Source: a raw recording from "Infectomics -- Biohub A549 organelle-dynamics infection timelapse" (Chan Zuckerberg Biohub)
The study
Live A549 human lung adenocarcinoma cells carrying a fluorescent organelle reporter and a viral-infection sensor are imaged in 3D over time by light-sheet fluorescence and label-free microscopy, with or without virus. With this marker, six fields were filmed with Zika virus (MOI 5, well B2) and six uninfected (well B1).

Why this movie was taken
It is one Zika field of that systematic collection, not chosen for what it shows. Top panel: fluorescence, green = TOMM20 (mitochondria), magenta = mCherry infection sensor. From general knowledge, not the record, such sensors are anchored in the endoplasmic reticulum and move into the nucleus when cut by the viral protease. Bottom panel: label-free phase of the same field, one plane. 66 frames, 30 min apart, 3.5 to 36 h after infection (taking the archive's hours post perturbation as the first frame); 0.186 µm per pixel. No virus addition is filmed. Fluorescence is a projection that may not span the full cell depth, at gamma 0.7 and fixed contrast; bright parts can saturate. Bleaching, drift and focus are uncorrected. Fields of one well may overlap.

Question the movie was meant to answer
Do the mitochondria, the sensor's location and brightness, and cell shape change over time in a culture given Zika virus, and if so when and in which cells?

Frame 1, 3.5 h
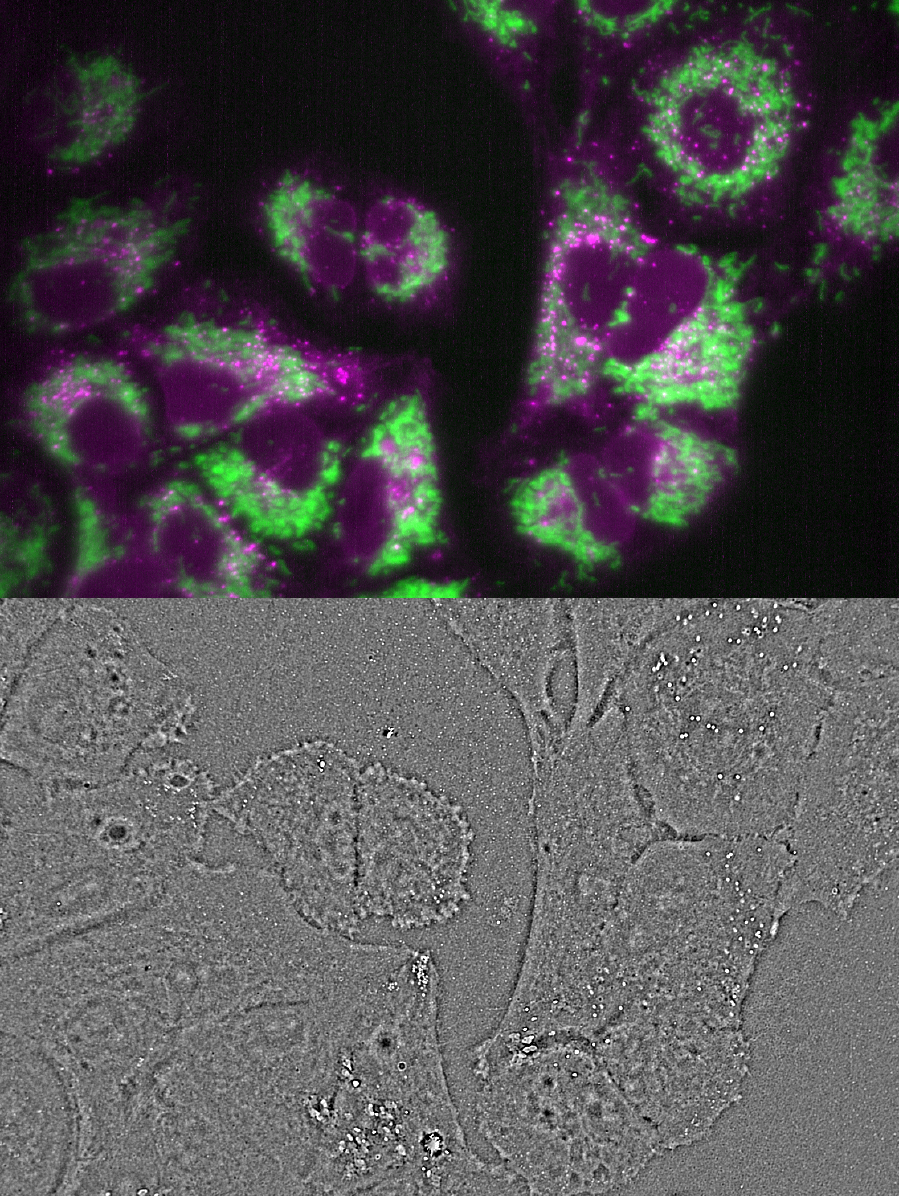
These A549 cells are spread, adherent lung epithelial cells, and at 3.5 h they look largely healthy. TOMM20 sits in the mitochondrial outer membrane, where it receives imported proteins. It shows dense mitochondria packed around or to one side of each nucleus, with short tubules reaching outward, the usual balance of fusion, fission and transport along microtubules.

Zika virus enters by endocytosis, translates its genome at the endoplasmic reticulum and builds replication compartments there. Its NS2B-NS3 protease cuts the viral polyprotein and, if the sensor works like published ER-anchored reporters [PMC9640912], would release mCherry to enter nuclei. The experiment asks whether and when that happens, and whether mitochondria and cell shape change with it.

The sensor already gives a dim, even signal in most nuclei, plus bright cytoplasmic puncta. Uninfected cells show nuclei just as dim at this stage, so this is baseline leakage or uncut reporter rather than protease activity, and a later rise within the same cell will be the telling sign. The puncta are probably lysosomes, where mCherry resists degradation.

Phase shows flat cells with intact, finely ruffled margins facing bare substrate. Two compact neighbours share a straight border and may be recent daughters. So may the lower-right pair, whose nuclei lie together with mitochondria on opposite outer sides. The cluster of refractile granules appears at the same place in uninfected fields, so it lies in the imaging path and is not part of any cell. No cell shows clear infection yet.

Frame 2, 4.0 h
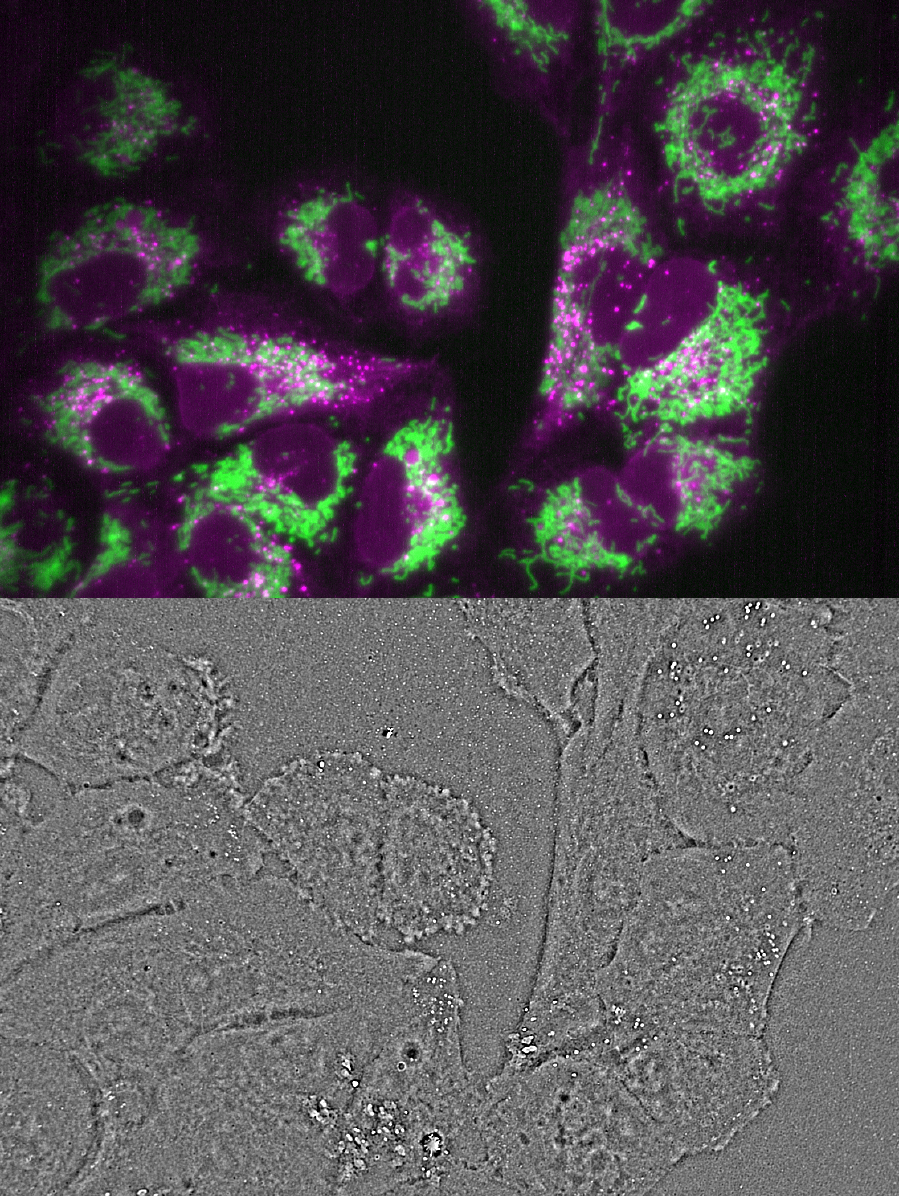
The cells keep their mitochondrial networks and show no sign yet that the viral protease is acting. TOMM20 now resolves into individual curved tubules, especially at the outer edges of the lower-right pair and the ring-shaped network around one nucleus. Sharper focus probably accounts for most of this, so I would not read it as mitochondria elongating. It does show that these networks are tubular rather than fragmented.

Nuclear mCherry stays dim and even, with no cell pulling ahead of its neighbours, which fits the baseline reading. The puncta remain cytoplasmic, crowded among the mitochondria; some lie over nuclei, where a projection cannot separate inside from above.

Cell edges are active: the upper-left cell carries a thicker ruffled margin toward open substrate, probably actin-driven membrane protrusion, while the compact pair stays together with beaded margins. A general shift of the field accounts for most apparent displacement. At 4 h, any infection would probably still be in entry or early translation.

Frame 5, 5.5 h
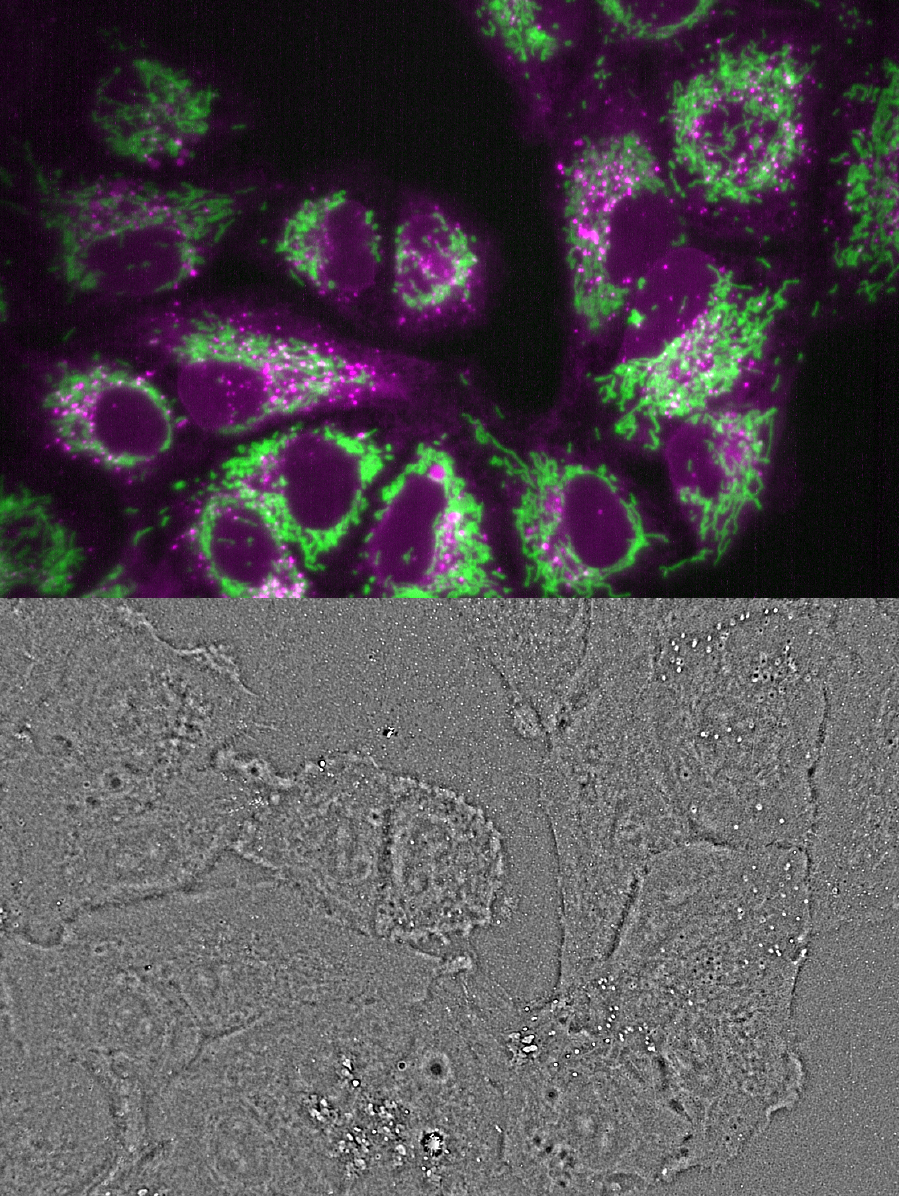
The cells are rearranging and migrating normally, with still no sign of viral protease activity. The clearest change is in the lower-right pair. At 4 h their nuclei sat against each other, with mitochondria packed on opposite outer sides; between 4.5 and 5 h the nuclei moved apart, and by 5.5 h the left cell's mitochondria surround its nucleus. Motors and microtubules probably repositioned both nucleus and mitochondria as the cell spread.

That cell also sends long mitochondrial tubules toward the narrow end of the cell-free cleft. There, phase and faint cytoplasmic mCherry show thin cell extensions closing in from both sides, probably lamellae making contact. This is relative movement between neighbours, so field drift cannot explain it.

TOMM20 networks remain tubular, without general fragmentation or collapse. Nuclear mCherry stays at its dim baseline and the puncta stay cytoplasmic. The compact pair keeps its straight border. Infection may be under way below what this sensor detects.

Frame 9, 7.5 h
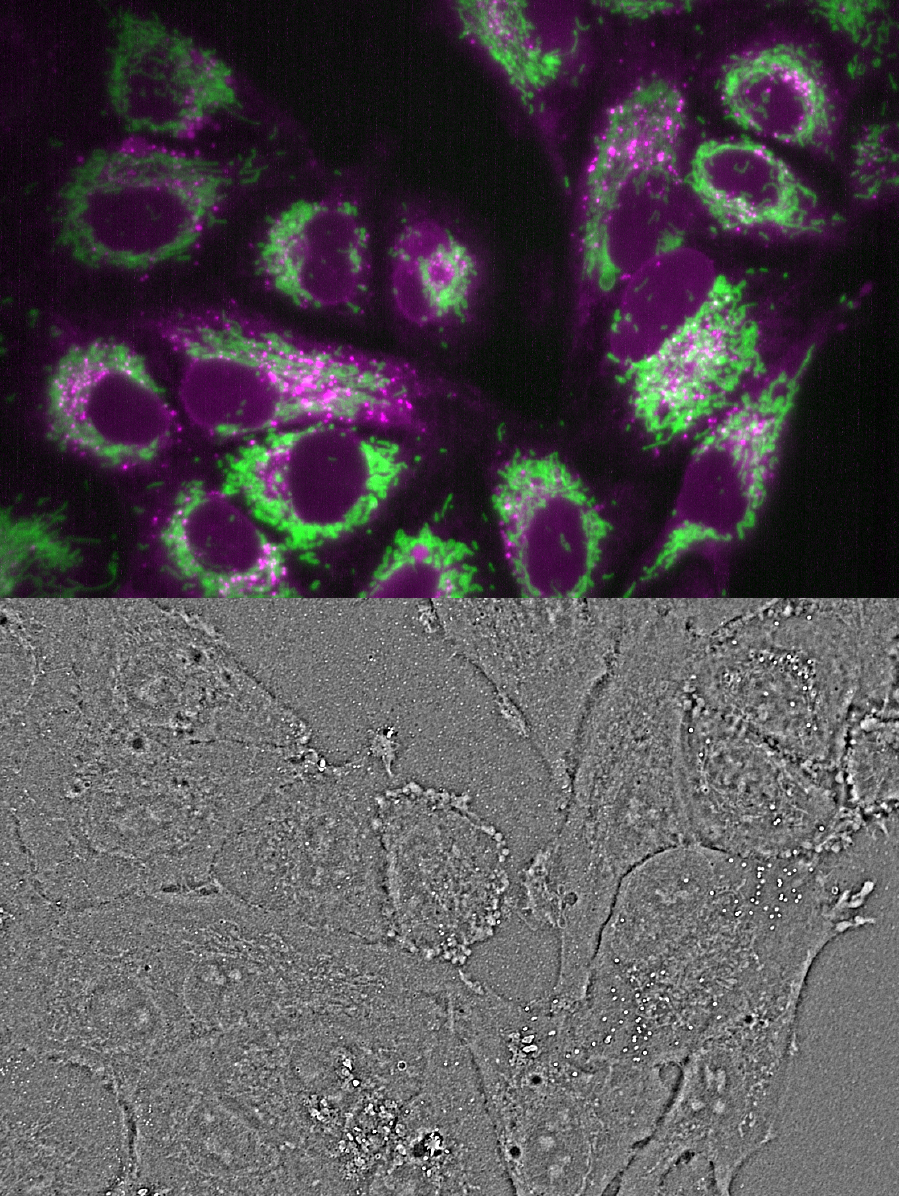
A cell in this culture has completed mitosis: the upper-right cell with the ring-shaped network is still flat at 6.0 h, rounded at 6.5 h, and split into two daughters by 7.0 h. When it is round, TOMM20 appears as short pieces around a cleared centre, probably the chromosome and spindle region. In other cells, Cdk1-driven Drp1 activity fragments mitochondria at mitosis, helping share them out. By 7.5 h each daughter has a tubular network around its nucleus. Their straight shared border and beaded margins resemble the compact pair's, supporting the recent-daughters guess.

In that older pair, the left cell has flattened while the right stays compact, its mitochondria gathering around an mCherry-bearing hub beside the nucleus. This may be organelle clustering near the centrosome; infection cannot be inferred from it.

The lower-right edge cell narrows into a spindle, its mitochondria drawn toward both ends, while its neighbour's long tubules toward the cleft have pulled back. Nuclear mCherry shows no clear rise in any cell, so protease activity remains undetected.

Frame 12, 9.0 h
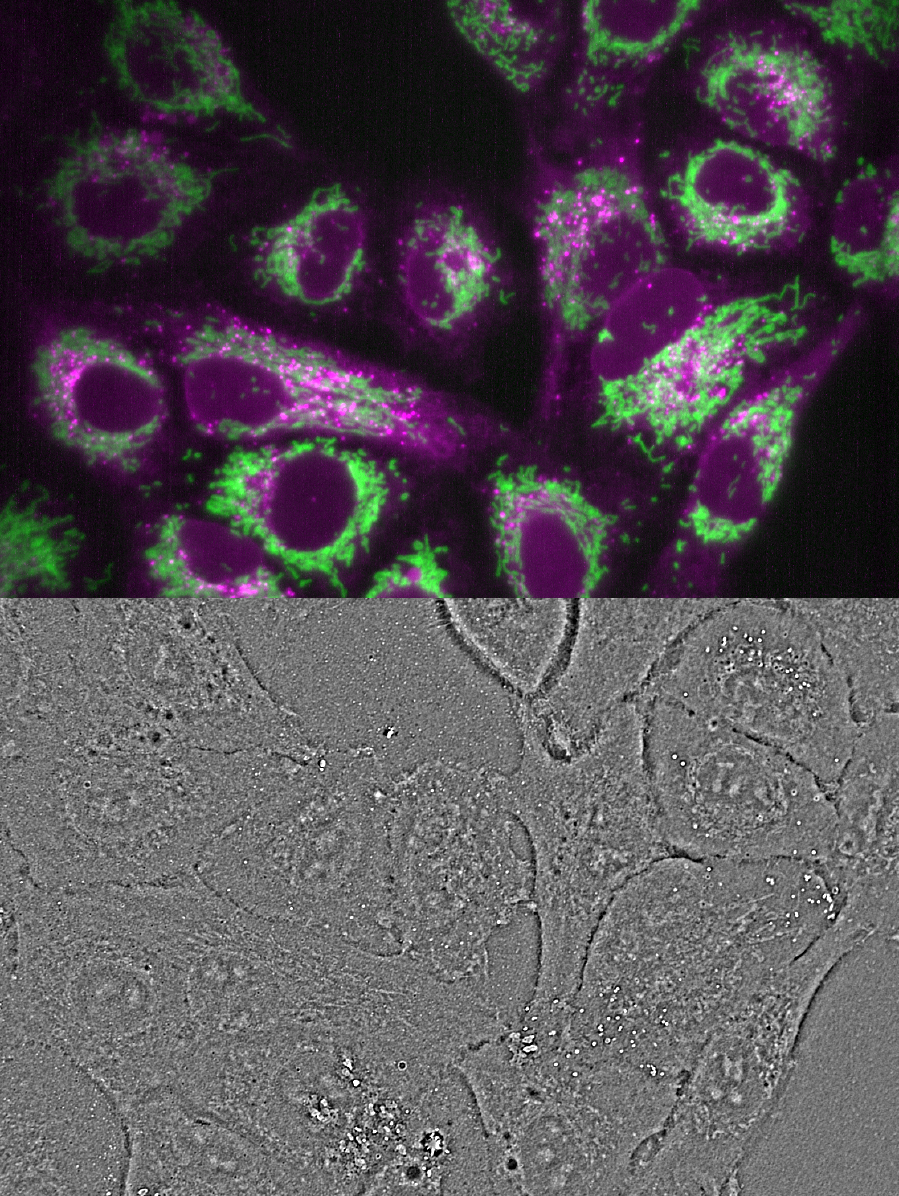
The recently divided cells are re-spreading and re-sealing the sheet, again without signs of viral protease activity. The compact cell of the older pair loses its beaded margin, pushes out a thin ruffled lamella by 8.0 h, and by 8.5-9.0 h has spread across much of the gap toward its neighbour. Its mitochondria fan out as separate tubules, though the mCherry-bearing hub beside the nucleus persists. That favours normal post-mitotic spreading, probably with organelles clustered near the centrosome, over an infection effect. The newer daughters also lose their beads and flatten, keeping a clear shared border.

The neighbour facing that gap draws its mitochondria from a long one-sided band into a rounder network about its nucleus. The lower-right spindle cell withdraws its lower mitochondrial tongue as the cleft beside it narrows to a remnant. At the top, one cell's margins become thick and sharp at 9.0 h, perhaps through retraction or early mitotic rounding.

Networks stay tubular and nuclear mCherry stays near baseline.

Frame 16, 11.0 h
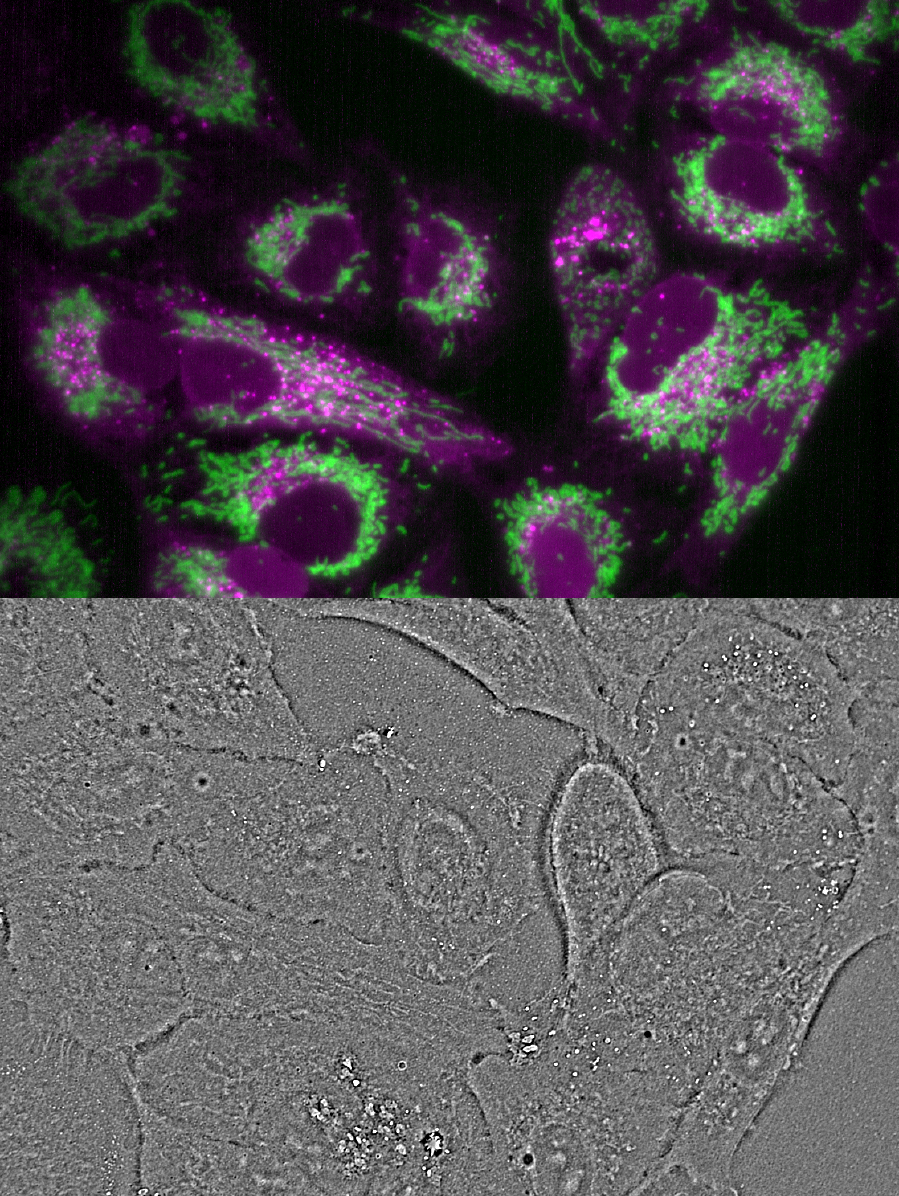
A second visible mitosis begins here: the cell above the large-nucleus cell near the centre stays spread with a round nucleus through 10.5 h, then by 11.0 h has pulled into a smooth-edged teardrop still tethered by a thin tail. Its TOMM20 network has broken into short pieces scattered through the cytoplasm. Its mCherry-filled nucleus is gone, leaving a small dark centre, probably condensed chromosomes excluding mCherry after nuclear envelope breakdown. The puncta have clumped beside it. Early death could look similar, but the resemblance to the 6.5 h division favours mitosis; visible daughters would settle it.

The top cell narrows at 9.5 h and then stretches along the open gap, so retraction and migration now fit better than the early mitotic rounding I suggested.

The elongated cell sends long mitochondrial tubules into its tip, while its left neighbour's nucleus shifts against it, leaving mitochondria behind on the far side. Interphase networks remain tubular.

The first nuclear mCherry rise also begins, in the lower-centre cell, the left member of the original lower-right pair. Its nuclear signal is flat from 5.5 to 9.5 h, then stands about 40% higher at 10.5 h, while neighbouring nuclei stay level. This fits early sensor cleavage; a related dengue reporter started moving at about 8 h [PMC9640912]. The rise is small, so nuclear compaction is not excluded.

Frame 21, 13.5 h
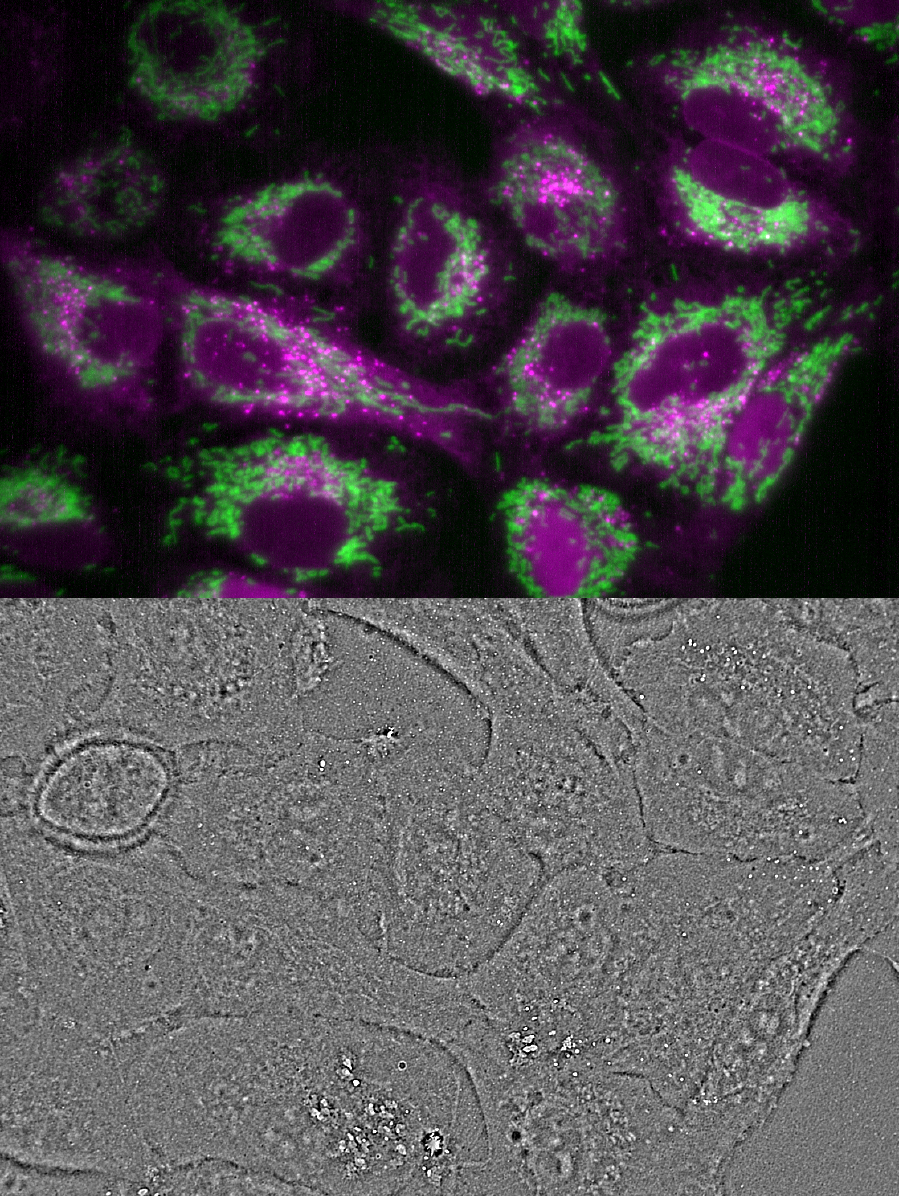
The suspected mitosis is confirmed: the teardrop cell has split into two daughters by 11.5 h, ruling out early death. Their TOMM20 starts as short pieces and rebuilds into networks as they spread, faster in the lower daughter, which has tubules around a clear nucleus by 12.5-13.5 h. That nucleus refills with mCherry to about its neighbours' level, so a soluble pool probably re-enters once the envelope reforms, without any need for new protease cleavage. The upper daughter keeps most of the puncta in a central cluster, suggesting uneven inheritance of these probable lysosomes.

The spreading daughters also close most of the gap toward the older pair. At far left, another cell is flat at 13.0 h but rounded by 13.5 h, with dim, fragmented TOMM20 and no mCherry-filled nucleus, probably entering mitosis. The lower-left corner cell rounds on retraction fibres at 11.5 h with broken TOMM20, and by 12.0-12.5 h a new border divides it from a second small network at the field edge, so it probably divided.

Two interphase nuclei are now gaining mCherry. The lower-centre nucleus is about twice its 9.5 h level, though it also becomes smaller, which concentrates the signal. The edge cell's nucleus, its neighbour in the original lower-right pair, rises by about half from 11.0 h without shrinking, so concentration cannot explain that one. These are the first good candidates for sensor cleavage, while other cells keep cycling.

